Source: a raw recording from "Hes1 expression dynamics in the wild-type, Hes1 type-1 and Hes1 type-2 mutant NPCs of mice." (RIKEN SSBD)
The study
Hes1 is a transcriptional repressor that represses its own promoter. Knock-in mice with a shortened (type-1) or lengthened (type-2) Hes1 gene were made to alter the delay in this feedback loop and crossed with mice carrying a luciferase reporter.

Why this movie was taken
It is the type-1 field (all three introns removed), one of three, with wild-type and type-2, each filmed on a different day. Dissociated embryonic cortical NPCs (E12.5 or E14.5, unknown which) are at 37 C in N2/B27 with bFGF and 1 mM luciferin; no stimulus is recorded. Grey is bioluminescence from a destabilised luciferase under the 2.5 kb Hes1 promoter; cells are visible only while they emit light. 40x oil objective, 580 s exposures, 116 frames, one every 10 min, 0 to 19 h 15 min, no gaps. Scale is uncertain (perhaps 1.5 µm per pixel). Frames are background-subtracted, smoothed (slightly in time too) and enlarged; contrast is fixed for this movie alone, so brightness cannot be compared between movies, and the brightest spots clip. Background mottling is noise, momentary specks may be cosmic rays, and a faint early field-wide ring or disc is probably leftover glow.

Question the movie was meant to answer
How does Hes1 promoter activity in individual type-1 mutant NPCs behave over time?

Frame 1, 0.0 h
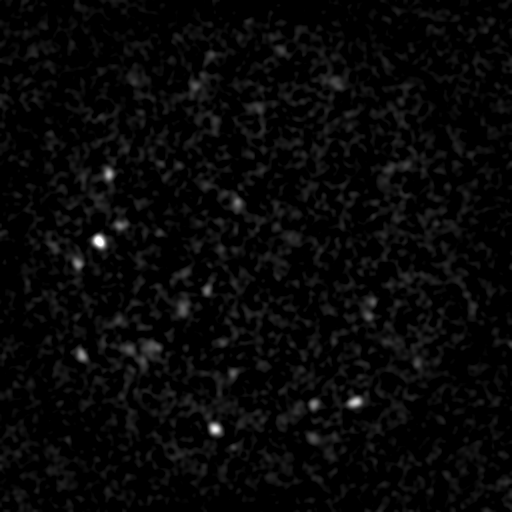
These neural progenitors carry a self-silencing gene: Hes1 protein binds its own promoter and shuts off transcription, then Hes1 mRNA and protein decay and the promoter reopens. In multipotent neural stem cells, other work shows Hes1 cycling with a 2-3 h period (PMC4523821), with high Hes1 holding back proneural genes such as Neurog2 and the Notch ligand Dll1, which helps keep cells undifferentiated. Models predict that sustained cycling needs a sufficiently long mRNA-processing delay (PMC12546922), as well as fast turnover. Splicing introns out is part of that delay, so the intron-less type-1 allele should make repressor sooner. Theory predicts weaker or damped oscillations, and the movie tests whether single cells still pulse. The luciferase comes from a separate transgene and reports the net activity of the Hes1 promoter, Notch drive minus Hes1 repression, slightly delayed and smoothed by luciferase lifetime and the nearly 10 min exposure; it does not show Hes1 protein itself.

At the start, promoter activity is very uneven: three cells emit strongly, about ten more glow weakly, some in loose groups, and others barely exceed noise. The cells therefore do not share one high level. They could be at different phases of a cycle, or hold different steady levels through differing Notch input, reporter output or health; one frame cannot tell. Silent progenitors are invisible, so the dark areas need not be empty.

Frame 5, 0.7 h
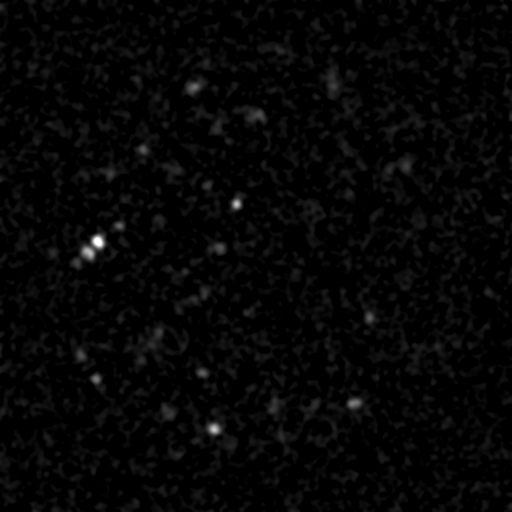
Individual progenitors are switching the Hes1 promoter up and down within tens of minutes, and not together. Right beside the brightest cell, a progenitor that was undetectable becomes faint by 0.3 h and strong by 0.7 h, while the dim cell on its far side stays in place and fades, so this looks like promoter activation rather than that cell moving. Another progenitor lights up by 0.3 h as a nearby one dims, and a central cell brightens and then holds. Over the same interval, several moderately active cells and a loose group fade toward noise.

Opposite changes in one dish argue against a shared cause such as luciferin supply. Probably Hes1 has decayed in the rising cells and is repressing in the fading ones, where the short-lived luciferase lets the drop show; Notch input or focus shifts could contribute. The brightest cell stays high, though clipping could hide changes. Type-1 cells are therefore dynamic, but single rises or falls do not yet show oscillation.

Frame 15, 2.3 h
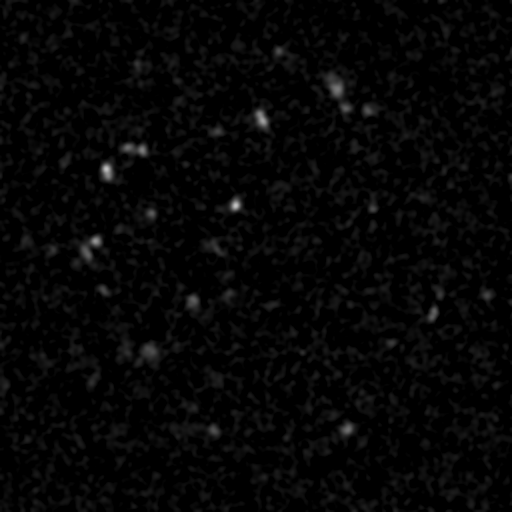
Some type-1 progenitors now complete a whole pulse of Hes1 promoter activity, so losing the introns has not locked every cell at one level. A cell in the lower centre, barely detectable at 0.7 h, peaks around 1.0-1.2 h, weakens by 1.5 h and is nearly gone by 1.8 h. The progenitor that switched on beside the brightest cell peaks around 1.0-1.2 h and then declines; its bright neighbour stays near clipping until about 1.5 h before fading too. Meanwhile an upper-left cell climbs strongly by 1.8 h, upper-central and upper-right cells rise by 2.3 h, and the central cell stays fairly steady.

This mixture again argues against a dish-wide cause. Rise and fall within an hour or two fits promoter opening followed by Hes1 repression, with the unstable luciferase clearing soon after. Transcriptional bursting, fluctuating Notch input or focus drift could look similar. A single pulse shows no period: the test is whether these cells fire again, and at regular intervals.

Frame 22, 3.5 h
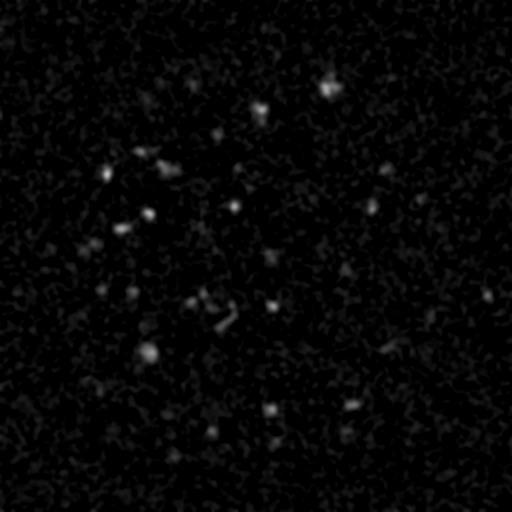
Type-1 progenitors keep opening and closing the Hes1 promoter out of step, and one may be firing again. A weakly active left-central cell drops almost to noise by 2.5 h, stays faint until 3.0 h, then climbs strongly by 3.5 h in the same place. That is the order expected if Hes1 represses the promoter and then decays, but the first signal was weak, so this is not yet a measured cycle.

Just below centre, another progenitor switches on from noise, peaks around 2.8-3.0 h and eases to roughly 60 per cent of that by 3.5 h, so its promoter is turned down but not shut. A cell beneath it rises and stays on. The upper-central signal falls until 3.0-3.2 h and recovers slightly displaced, so a neighbour or cell movement could mimic re-firing. The central cell dims only modestly, while the upper-left cell stays high until about 3.0 h and then eases, so durations differ widely. Such irregularity could reflect a weakened feedback loop plus bursting, but it need not be a mutant effect: the wild-type field filmed the same way is also asynchronous and uneven.

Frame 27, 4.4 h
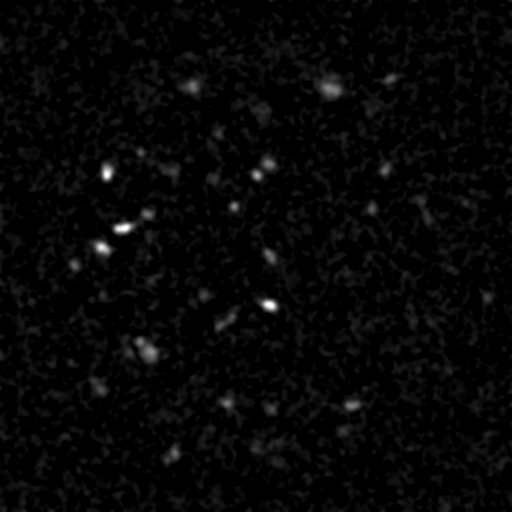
Neighbouring progenitors are moving the Hes1 promoter in opposite directions. In the left-central row, one cell strong at 3.5 h dims steadily from about 3.7 h, while the cell beside it brightens to clipping by about 4.2 h and a third climbs from 3.8 h and is strong by 4.0-4.2 h. This third emitter lies about a cell's radius from where the brightest starting cell had faded, so it may be that cell re-firing or a neighbour. In other Notch systems, high Hes1 lowers Dll1 and so the signal a neighbour receives. Such coupling could shape this pattern, but contacts are invisible here and independent cycles would sometimes oppose each other by chance.

Elsewhere, the upper-central signal falls nearly to noise, the arc-shaped upper-left group fades, and two adjacent cells between these regions and the centre switch on from near noise by 4.0 h. The lower of two cells below centre, which had stayed on, now rises to one of the strongest signals. The one just above it, which peaked near 2.9 h, recovers in place to a second maximum at about 4.2-4.4 h, a repeat after roughly 1.3 h without full shutdown. An upper-right cell rises, peaks at 3.9-4.0 h and halves by 4.4 h. The central cell stays on until about 4.0 h, then weakens.

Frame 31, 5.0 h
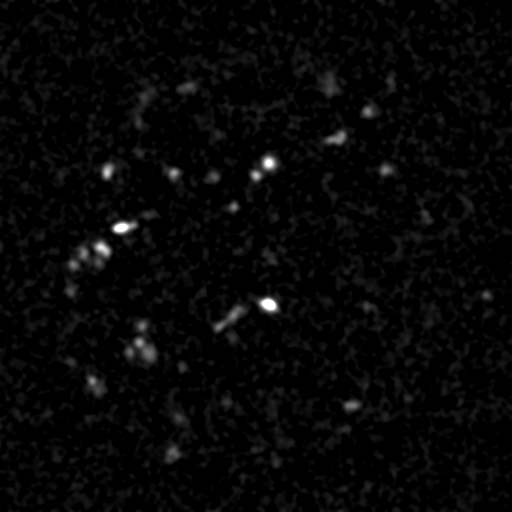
Hes1 promoters open in local groups of type-1 progenitors, but each cell keeps its own timing. In the left-central row, two cells stay strongly active while the one that had been fading sinks almost to noise, and faint new emitters appear beside the row, one from about 4.3 h and others from 4.7-4.9 h. Several neighbours active together weaken the idea that contact simply forces opposite states; in mouse spinal cord, small clusters of progenitors share similar levels of the related repressor HES5 (PMC8144840). Shared ancestry or similar Notch input could align them, as could chance.

In the adjacent pair that switched on by 4.0 h, one cell holds steady while the other surges by 4.9-5.0 h. Toward the upper right, a broad signal fades in place as two separate cells rise from near noise, so movement of that source is unlikely.

The central cell, on since the start, has dimmed to about half its earlier output but is still clearly on, whereas the cell beneath it stays near clipping. Such long active phases beside shorter pulses could reflect poorly timed repression or prolonged Notch drive, but wild-type progenitors filmed the same way also include cells active for hours. An elongated emitter also strengthens, probably luciferase filling a stretched cell, or two touching cells.

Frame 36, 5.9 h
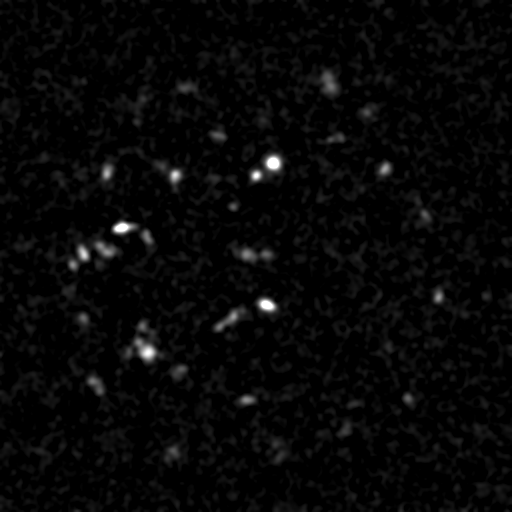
Type-1 progenitors continue to split between sustained and changing Hes1 promoter activity. In the lower-left group, one cell strengthens from about 5.5 h while the cells touching or near it weaken. In the left-central row, one member brightens as its neighbour fades, and another emitter appears beside the row by 5.7 h. Notch-mediated opposition could contribute, but the adjacent upper-central pair stays strongly on together, so contact alone does not set opposite states.

The long-active central cell keeps fading in its own place. Below it, two emitters rise side by side from about 5.3 h. The left one comes up from noise. The right one is the cell that peaked near 2.9 and 4.3 h: it falls to under half by 5.0 h and climbs to a third, similar maximum at about 5.7 h. Three maxima 1.3-1.4 h apart in one place is the order expected of Hes1 decay and renewed repression, but it is faster than a 2-3 h cycle and the cell never goes dark.

Two cells left of the upper-central pair dip and recover in place within about an hour, with their lows close together near 5.4 h. Transcriptional bursts, shared input or focus drift could explain it. Three cells remain near clipping, consistent with prolonged promoter drive or weak repression, though smaller pulses could be hidden.

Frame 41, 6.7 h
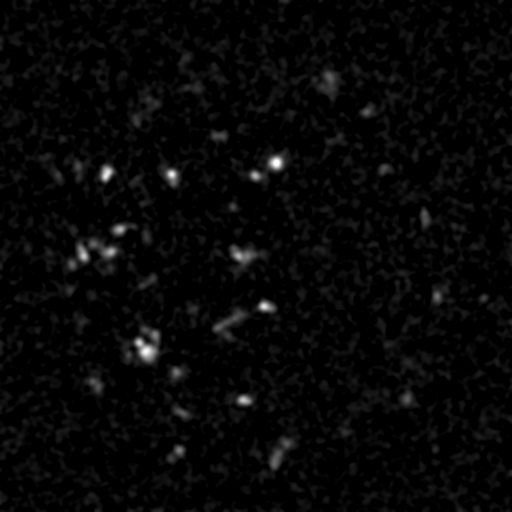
Prolonged Hes1 promoter activity is ending in the strongest type-1 progenitors, so these cells were not locked on. The cell beneath the centre dims steadily from about 6.2 h and has lost nearly half its output by 6.7 h. In the upper-central pair the left member falls about as much, the brighter right one only by about a quarter. The bright left-central cell stays near clipping until 6.5 h, then halves by 6.7 h. Delayed Hes1 repression followed by rapid luciferase loss fits, but clipping may have hidden the start of that fall, and a focus change could exaggerate it.

Other cells rise meanwhile, arguing against a dish-wide decline: two small neighbours join the persistent emitter in the lower-left group, the leftmost of the two upper-left cells that recently dipped strengthens, and an elongated emitter appears near the bottom from about 6.2 h. A far-right cell that switched on from noise at 5.9 h peaks at 6.2-6.4 h and is already falling by 6.7 h, as prompt repression would produce.

The original central cell is now nearly silent in its own place after about six hours. Just below it, the right-hand emitter that had peaked three times fades while its left neighbour strengthens, and the two merge into one irregular source that can no longer be split into cells.

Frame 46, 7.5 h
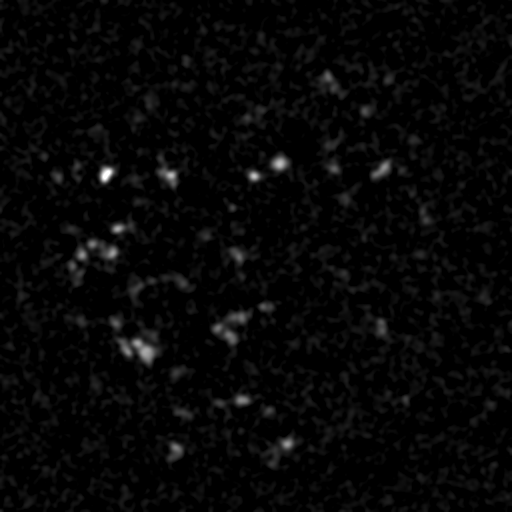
Hes1 promoter activity is shutting down slowly in the cells that had been on longest, while others open theirs. The cell beneath the centre keeps dimming and is weak by 7.5 h, a decline of over an hour. Luciferase is short-lived, so transcription probably tapers rather than stopping at once, as gradual Hes1 build-up or waning Notch drive would produce. In the upper-central pair, the brighter member fades while its partner holds. The two upper-left cells diverge, the left staying near clipping as the right weakens, so their earlier shared dip did not mark lasting synchrony.

An upper-right cell climbs from about 7.0-7.2 h and peaks near 7.4 h. The same cell had maxima near 4.0, 5.2 and 6.0 h and had just sunk to about a quarter, so its promoter reopens repeatedly in place, though at uneven intervals of roughly 0.8-1.4 h. The far-right cell completes its pulse, near noise by 7.5 h after about an hour and a half. Another cell beside the lower-left group's main emitter rises by 7.0 h as that emitter dims.

The elongated emitter near the bottom now looks more like two cells: its upper end brightens as its lower end fades, although a cell body shifting along a process could look similar. The irregular source below the centre also declines.

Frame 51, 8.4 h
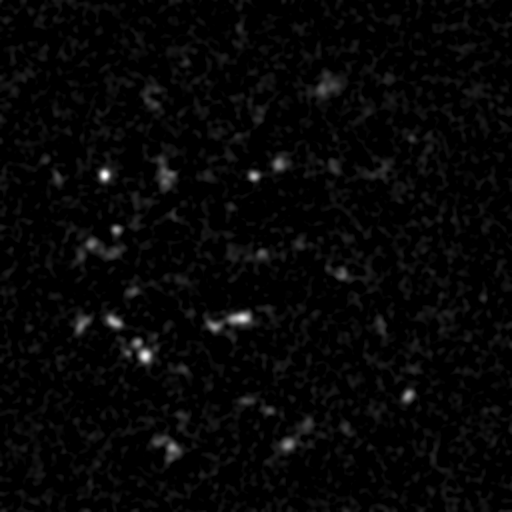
Type-1 progenitors again open and close the Hes1 promoter locally. In the left-central row, two members dim from about 7.5 h, a third holds until about 8.2 h and then eases, and the uppermost stays on at a lower level. Just below the row two cells beside the lower-left group climb, one since about 7.2 h and the other from near noise after 8.0 h, and both are clearly on by 8.2-8.4 h. Shared Notch input or ancestry could align parts of the row, but its members do not shut down together.

The repeating upper-right cell has fallen to about a third by 8.0 h and approaches noise by 8.4 h, consistent with quick Hes1 repression, though its light also splits and spreads. The leftmost upper-left cell stays near clipping, so durations still vary widely. A lower-right cell switches on from about 8.0 h.

In the cluster below and left of centre, one lobe strengthens as another vanishes, so these are probably separate cells. The main lower-left emitter looks brighter by 8.2-8.4 h, but its total light hardly changes while the spot becomes rounder and more compact. Cell rounding or refocusing, not more transcription, therefore explains most of that brightening.

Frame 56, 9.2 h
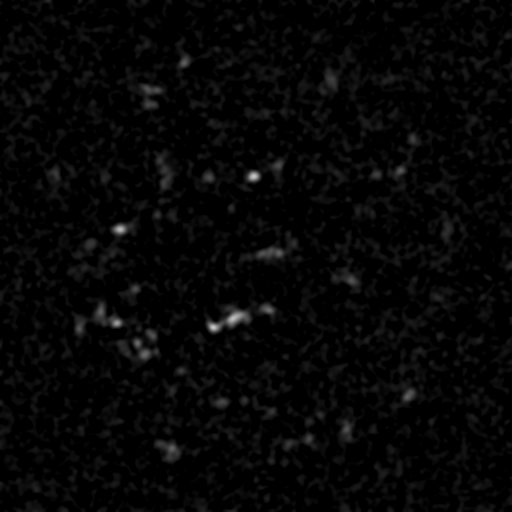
A long Hes1-active phase ends abruptly here. The leftmost upper-left progenitor, near clipping until 8.5 h, drops sharply by 8.7 h and is almost at noise by 9.0 h, its light roughly halving with each 10 min frame. If the cell is still healthy and in focus, luciferase must clear at least that fast, so the hour-long declines seen earlier probably reflect transcription tapering. Death, detachment or loss of focus could also produce such a steep fall.

The main lower-left emitter loses well over half its total light, a real decline this time. The lower-right cell falls to about half its 8.5 h peak by 9.0 h but then holds, so its promoter is turned down without closing.

More cells fall than rise, but activation continues: one left-central cell strengthens as its row-mates fade, and a new emitter joins the chain below centre from 8.5 h. The upper-central pair diverges, the left member holding steady as its partner dims toward noise, which suggests each cell times its own promoter.

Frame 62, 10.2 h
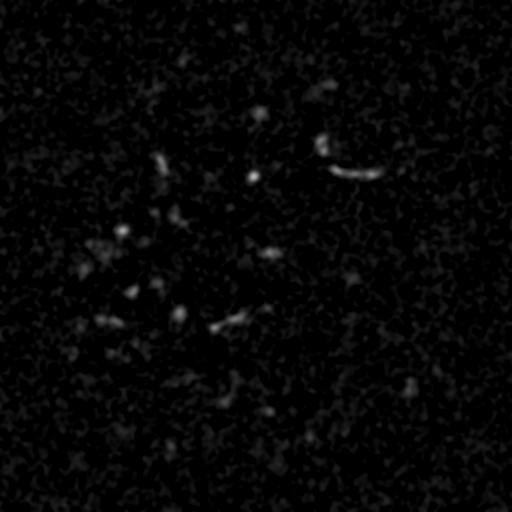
Hes1 promoter activity is opening in a new upper-right group while older active cells close down. There, weak signal strengthens at one end by 9.5-9.7 h, and by 9.9-10.2 h it has become a long, curved emitter several cell-widths in length. This is probably a stretched progenitor with luciferase filling its process, although a row of touching cells could look the same. A compact neighbour switches on beside it by 9.9 h and keeps rising, so the two open nearly together; shared Notch input, ancestry or chance could explain that.

The chain below centre dims gradually from about 9.5 h, as a cell at its left rises from near noise by 9.7 h. Several small lower-left emitters also fade, and the left-central cell eases from about 9.7 h. These mixed changes still argue against a dish-wide cause. The left upper-central cell remains strongly on as its partner sinks to noise by 9.7 h, so sustained drive and prompt shutdown again coexist, without a regular repeat.

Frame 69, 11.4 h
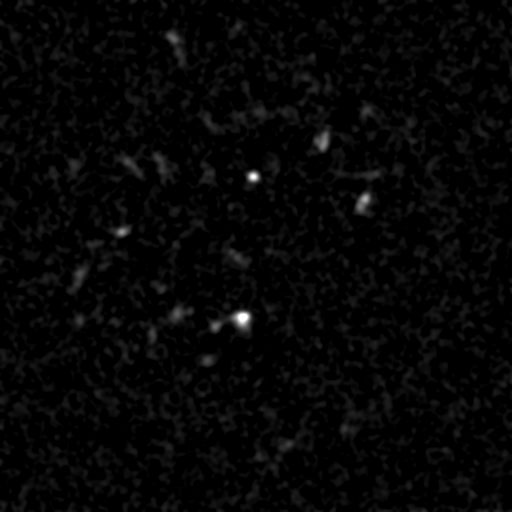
Hes1 promoter activity surges in one type-1 progenitor of the chain below centre, while the stretched upper-right emitter shuts down. The chain cell strengthens slowly, then jumps to clipping between 10.7 and 11.0 h and stays there. Renewed transcription after Hes1 decay, or a strong Notch input, would produce this. Its light also becomes rounder, but its total light more than doubles, so compaction alone does not explain the rise. Its fainter neighbour does not follow.

The curved emitter does not fade as one: its left end dims from about 10.4 h while its right end brightens until 10.7-10.9 h and only then falls, and both are weak by 11.4 h. That order favours touching cells with their own timing, or luciferase shifting along one cell, over uniform shutdown of a single stretched cell. Just below it, another progenitor switches on from 10.7 h as it fades; lateral Notch signalling or chance could link them.

The left-central cell climbs again to a maximum near 11.0 h, its third in place after about 7.4 and 9.5 h, dipping to roughly half or less between them. That spacing is close to a wild-type cycle, but the cell never goes dark. The remaining upper-central cell dips at 10.4-10.7 h, then recovers without switching off. Several lower-left cells meanwhile fade toward noise.

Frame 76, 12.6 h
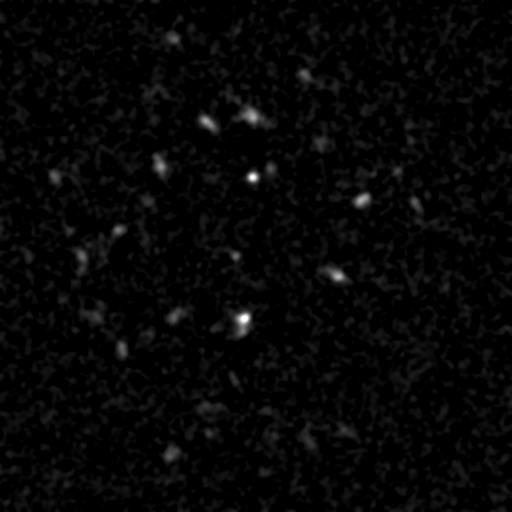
More type-1 progenitors open the Hes1 promoter than close it here, and one shows a possible repeat. The cell below the former curved emitter, strong at 11.4 h, weakens by about 12.1 h and recovers in almost the same place by 12.4-12.6 h. Its peaks are only just over an hour apart, shorter than the usual wild-type cycle, and the signal never vanishes. Its shape also becomes more compact, so bursting, movement or refocusing could mimic re-firing.

Just above the sustained upper-central cell, two progenitors climb together from near noise from about 11.7-12.1 h, while a third to their right fades. The sustained cell's former partner faintly reappears by 12.1 h after more than two hours near noise, perhaps because Hes1 decayed, though another cell could have moved in. Right of centre, a cell goes from faint at 12.4 h to strong by 12.6 h, so the promoter can open quickly.

The bright chain cell remains near clipping, with a growing lower lobe that is probably a process or a touching cell.

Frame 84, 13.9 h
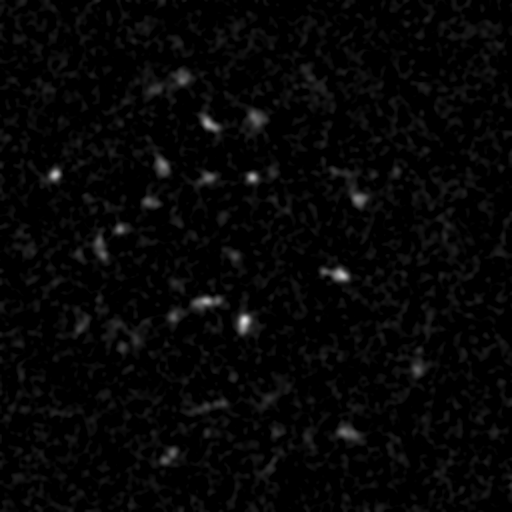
Two neighbouring upper-left progenitors move the Hes1 promoter in opposite directions and then swap back. The upper one weakens from 12.7 h to a low around 13.1-13.4 h, while the cell just below rises from near noise, peaks at 13.1-13.2 h and fades. The upper cell then recovers in place by 13.7-13.9 h. Mutual Notch signalling could produce this alternation, but one exchange could also be chance. The upper cell's previous maxima came near 10.2 and 12.7 h and it is still climbing at 13.9 h, so this is its third rise in the same place. It falls to about half between them and never goes dark, which fits repeated partial repression at uneven spacing, though bursting or focus changes could do the same.

In the chain below centre, a faint spot at 13.1 h grows into an elongated emitter by 13.7 h, either luciferase filling a stretched progenitor or touching cells switching on. The far-left cell also climbs.

Meanwhile the sustained upper-central cell dims until about 13.2-13.4 h and then holds, so its promoter is turned down but not shut off. The two cells above it, which rose together, now diverge: the left dips and recovers as the right fades.

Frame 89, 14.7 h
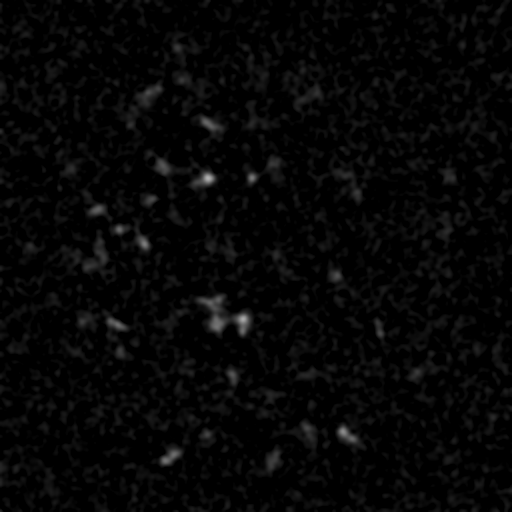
Type-1 progenitors keep replacing one another as the Hes1-active cells. The chain cell that surged around 11 h is finally leaving its high state: it dims progressively after 14.1 h but is still clearly on at 14.7 h. Its activity thus lasted over three hours and is tapering, as gradual Hes1 build-up or waning Notch drive would produce. Beside it, the elongated emitter weakens while a new lobe appears beneath it from 14.2 h and strengthens by 14.7 h. A neighbour opening its promoter is likely, though a cell body shifting along a process could look similar.

The far-left cell behaves differently, falling to noise by about 14.4 h soon after its climb, which fits prompt repression but also loss of focus. The cells right of centre and at upper right fade too. The upper-central cell that has been on since about 4 h holds until 14.5 h and is dropping by 14.7 h, while the cell to its left, which had switched on after about 13.2 h, brightens in place. Meanwhile two left-central progenitors emerge from noise from about 14.4 h, so the losses are not dish-wide. The upper of the alternating upper-left pair passes its latest maximum at about 14.1 h and eases again, some 1.4 h after the one before.

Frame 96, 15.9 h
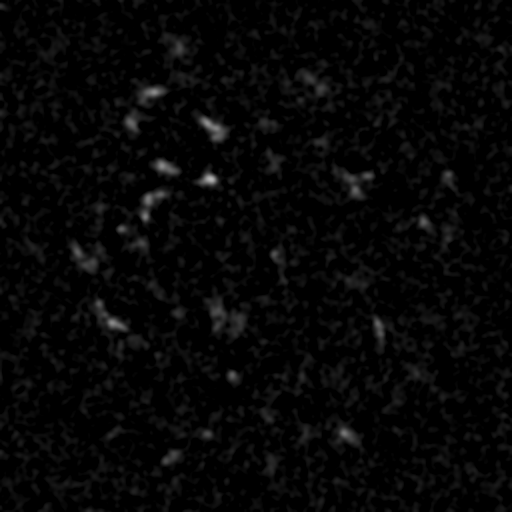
The longest Hes1-active phase in the field ends here: the sustained upper-central progenitor, continuously on since about 4 h, shuts to noise between 14.7 and 15.0 h. Its light at least halves with each 10 min frame, so transcription probably stopped rather than tapered, though death, detachment or loss of focus could look the same. The bright upper-central cell still on is its left neighbour, active only since about 13.2 h.

Activity also closes across the chain below centre. The cell that surged around 11 h drops quickly after 14.7 h and is a faint haze by 15.4 h, and the lobe beneath the elongated emitter fades too. Shared loss of Notch input could align these cells, though their signal also becomes diffuse, so defocus may contribute.

Shorter pulses fit prompter repression: a left-central cell that emerged around 14.4 h peaks near 15.1 h and is down to a quarter by 15.9 h, and the lower-left emitter peaks around 15.1-15.3 h before easing. Nearby, a faint spot almost disappears by 14.9 h, then a curved, beaded emitter builds there from 15.2 h, probably a stretched progenitor or touching cells rather than proven re-firing. The upper-left cell above it stays at its low until about 15.4 h and recovers by 15.9 h, its fourth rise in place, nearly two hours after the last. A branched upper-right group switches on by 15.7-15.9 h.

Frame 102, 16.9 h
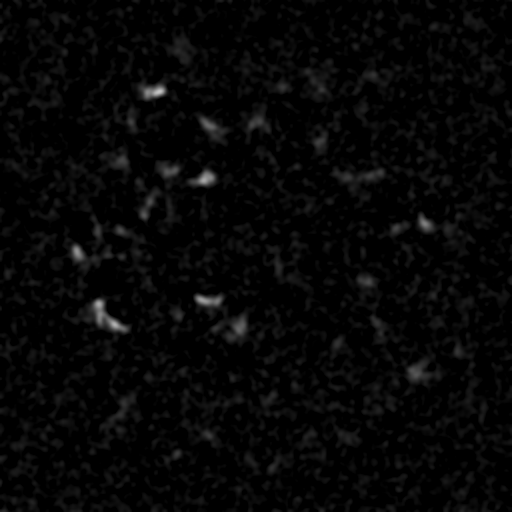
Hes1 promoter activity returns to the chain below centre soon after it seemed to shut down. As the left-hand haze thins, a crescent-shaped emitter appears at its upper edge by 16.2-16.4 h and is strong by 16.7 h, while a cell beside it brightens modestly by 16.4 h. Renewed transcription after Hes1 decay is possible, but diffuse light becoming a sharp crescent could equally be a neighbour switching on, or a cell moving or refocusing.

The lower-left emitter, whose lower arm had eased, strengthens along both arms from about 16.6 h. The lower arm may be re-firing, climbing again more than an hour and a half after its last peak without having gone dark; the upper arm had no such earlier peak and has been rising since about 15.5 h, which suggests two touching cells.

The curved, beaded emitter dims from about 16.2 h to roughly half its maximum by 16.9 h but does not go dark. The upper-left cell above it, having peaked around 16.0 h, eases to about half. The branched upper-right group loses its lower limb first, suggesting separate cells. The bright upper-central cell that came on after 13.2 h stays on, so timing remains cell-specific.

